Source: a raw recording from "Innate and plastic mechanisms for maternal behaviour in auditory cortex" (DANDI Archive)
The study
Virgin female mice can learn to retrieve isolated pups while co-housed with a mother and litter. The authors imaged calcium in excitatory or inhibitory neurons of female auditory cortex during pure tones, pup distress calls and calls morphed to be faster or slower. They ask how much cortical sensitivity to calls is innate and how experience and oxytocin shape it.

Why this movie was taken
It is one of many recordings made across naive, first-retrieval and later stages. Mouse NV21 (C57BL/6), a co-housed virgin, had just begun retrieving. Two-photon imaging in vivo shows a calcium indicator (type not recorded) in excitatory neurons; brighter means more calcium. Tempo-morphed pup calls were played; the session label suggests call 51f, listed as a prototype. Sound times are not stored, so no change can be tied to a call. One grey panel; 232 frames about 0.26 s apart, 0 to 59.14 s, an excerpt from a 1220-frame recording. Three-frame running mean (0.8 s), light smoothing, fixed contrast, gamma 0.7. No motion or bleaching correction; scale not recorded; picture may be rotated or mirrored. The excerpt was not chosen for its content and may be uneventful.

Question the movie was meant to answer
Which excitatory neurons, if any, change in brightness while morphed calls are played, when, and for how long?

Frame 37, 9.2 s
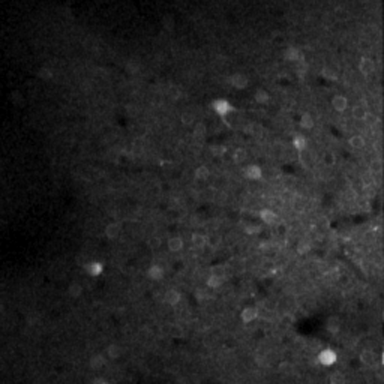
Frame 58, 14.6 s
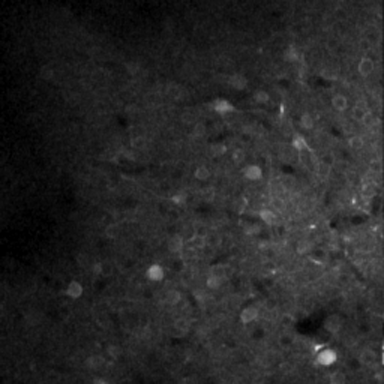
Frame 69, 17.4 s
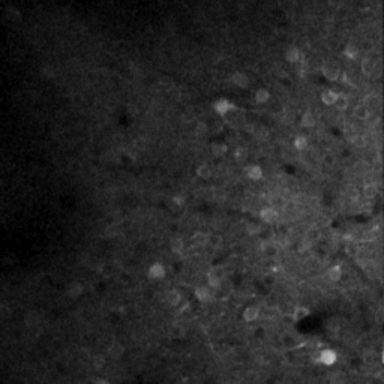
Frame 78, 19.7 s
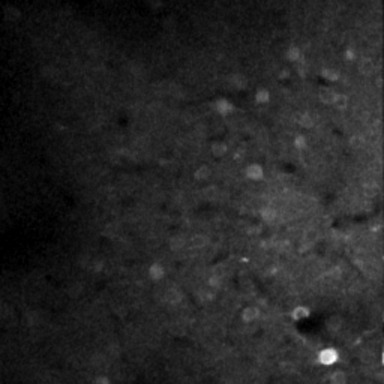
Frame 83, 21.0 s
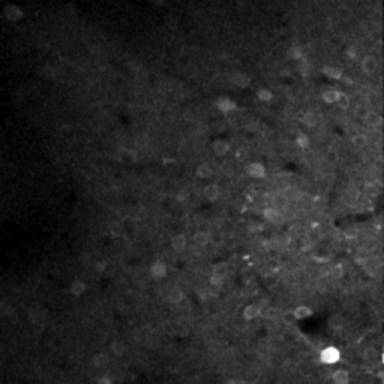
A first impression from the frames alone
A distal dendritic branch lights repeatedly while the soma above it stays flat. In the frames, a branched process below an unchanging soma is bright at 11.8 s, brightest at the end away from the soma. Small spots at the same one or two places return at 13.3, 14.6-15.1 and 21.0 s, and faint ones may already be there at 0-1.5 s. The soma shows no matching rise. Spikes propagating back from that soma should normally raise somatic calcium too. A local dendritic spike or clustered synaptic input is therefore possible (inference). Alternatively, the branch belongs to a cell outside the plane. The notes mention the 11.8 s event but not its return.

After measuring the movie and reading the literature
Flashing branch probably just passes a quiet cell
In all five clear flashes seen in two recordings the branch lit while the nerve-cell body above it stayed dark, but in the two brightest flashes the branch visibly ran on past that body, so it most likely belongs to another cell and is not evidence of a branch firing by itself.

The test that would decide ownership, a z-stack, cannot be run on these files, and one test came out weaker than my first reading: the arm beyond the soma is individually significant in only 2 of 5 events. I therefore claim less.

What is seen. In mouse NV21 a forked process below a round cell body lights at 11-13 s (tip 30.6 SD). In a second recording of the same field it lights four more times. In 5 of 5 events the soma, excluding the left edge where the arm crosses, stays within 0.9 SD of no change, and the same region rises 11.7 SD at sister frame 86 while the branch is at baseline. So the soma is readable, and branch and soma were active separately: five times one way, once the other. The left edge alone rises in 4 of 5 events, as a process lying over it would produce.

What is partly seen. The arm appears on the far side of the soma in the two events with the largest tip rises (3.2 and 4.3 SD), marginally in a third, and not in two. Averaged over all five it ranks first of 181 positions. Fainter events may simply lack the contrast, but I have not shown that. The fork opens toward the soma with its brightest part away, so the bright end is probably a stem rather than a distal tip (inference). As a control, two neurons with an attached process in plane lit with it, in one detected event each; two other control boxes gave no event.

The first reader's 'returns' exist at 6-7 SD, but their shape is closer to a two-spot pattern than to the fork. Because the null reaches the same match, a second crossing process is likely and not proved.

Could processing have made it? A single optical plane is a projection of several microns of depth, and that is exactly how two cells can look joined. The three-frame mean hides any order of spread along the branch and stretches durations. It cannot create a fork in one place, nor repeat it in another recording; shift-corrected soma values agree with raw ones. The excerpts cover 232 of 1220 frames each, so event rates mean little.

Untested: cause, mechanism, sound link, and any other branch or mouse.

Nearest opened work, PMC6821494, already warns that crossing processes mimic independent dendritic events. Nothing of principle is new. I put a passing process of another neuron at 75%, and a local event in this soma's own dendrite at 10%. The source paper could not be opened.

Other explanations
1. Local spike or clustered input in a dendrite of the visible soma, about 10%. For: soma flat in 5 of 5; far arm missing in 3 of 5. Against: arm beyond the soma in 2 of 5 and in the mean; the 1 soma event did not enter the branch; branching polarity.
2. Dendrite of another neuron, but a local rather than whole-cell event. Part of the 75% and not separable here, since the owner is unseen. Tip, mid and neck peak within one frame in the main event; sister 102 has tip 8.6-10 with neck only 0.6, which could be local, or weaker calcium in a thin arm.
3. Axon, about 8%. For: spot-like returns. Against: smooth, thick stem with a fork.
4. Another unresolved arrangement (two processes meeting by chance at the soma), about 5%.
5. Motion, focus or display artefact, about 2%. Against: shift-corrected values agree, same shape in an independent recording, gradual decay.
6. Sound response: not testable, sound times absent.

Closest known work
Nearest: PMC6821494 (opened, passages), soma and contiguous dendrite imaged together in motor cortex. Same question of dendrite against soma. It finds most dendritic transients coincide with global events, independent ones rare and rarer in L2/3, and states that crossing axons and boutons would otherwise appear as strongly independent activity. Differs: dendrites traced in 3D, boutons segmented and excluded. Left as new here: nothing of principle, only one more example of that confound.
PMC6974354 (opened, passages): V1 layer 5; branch-specific tuft activity rare; discusses overlapping dendrites and motion. Differs: known ownership, other area.
PMC9233502 (opened, passages): auditory cortex L2/3 dendrites, z-stacks in all experiments and tuft dendrites followed to their soma. Same area; differs: anaesthetised, fear learning.
PMC6664352 (not opened, abstract only): review on interpreting such signals.

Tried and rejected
Right arm box: 1.7 SD, not significant alone, visible only in event images and their mean. Arm further up (rows 147-153): 1.8 main; 2.3, -0.6, 0.7, 1.1 sister, so its course above row 153 is unproved. Correlation map seeded on the tip found no owner soma common to both recordings. A second fork near (190,240) as the same neuron: co-active in main 48 and sister 22, 102, silent at 119 and 161; not accepted. Weak spots as a proved second source: withdrawn to likely, because the null reached 0.77. Tip/mid decay difference as compartmental kinetics: dropped, overlapping process and 0.8 s averaging. Elongated transients: 17, 16, 41, 22, 0, 11 per movie, with 3, 6, 4, 2, 0, 0 inverted detections as an error estimate; rec_15980931 also gave no soma-like events, so its 0 shows low sensitivity. The first count failed on a software error.

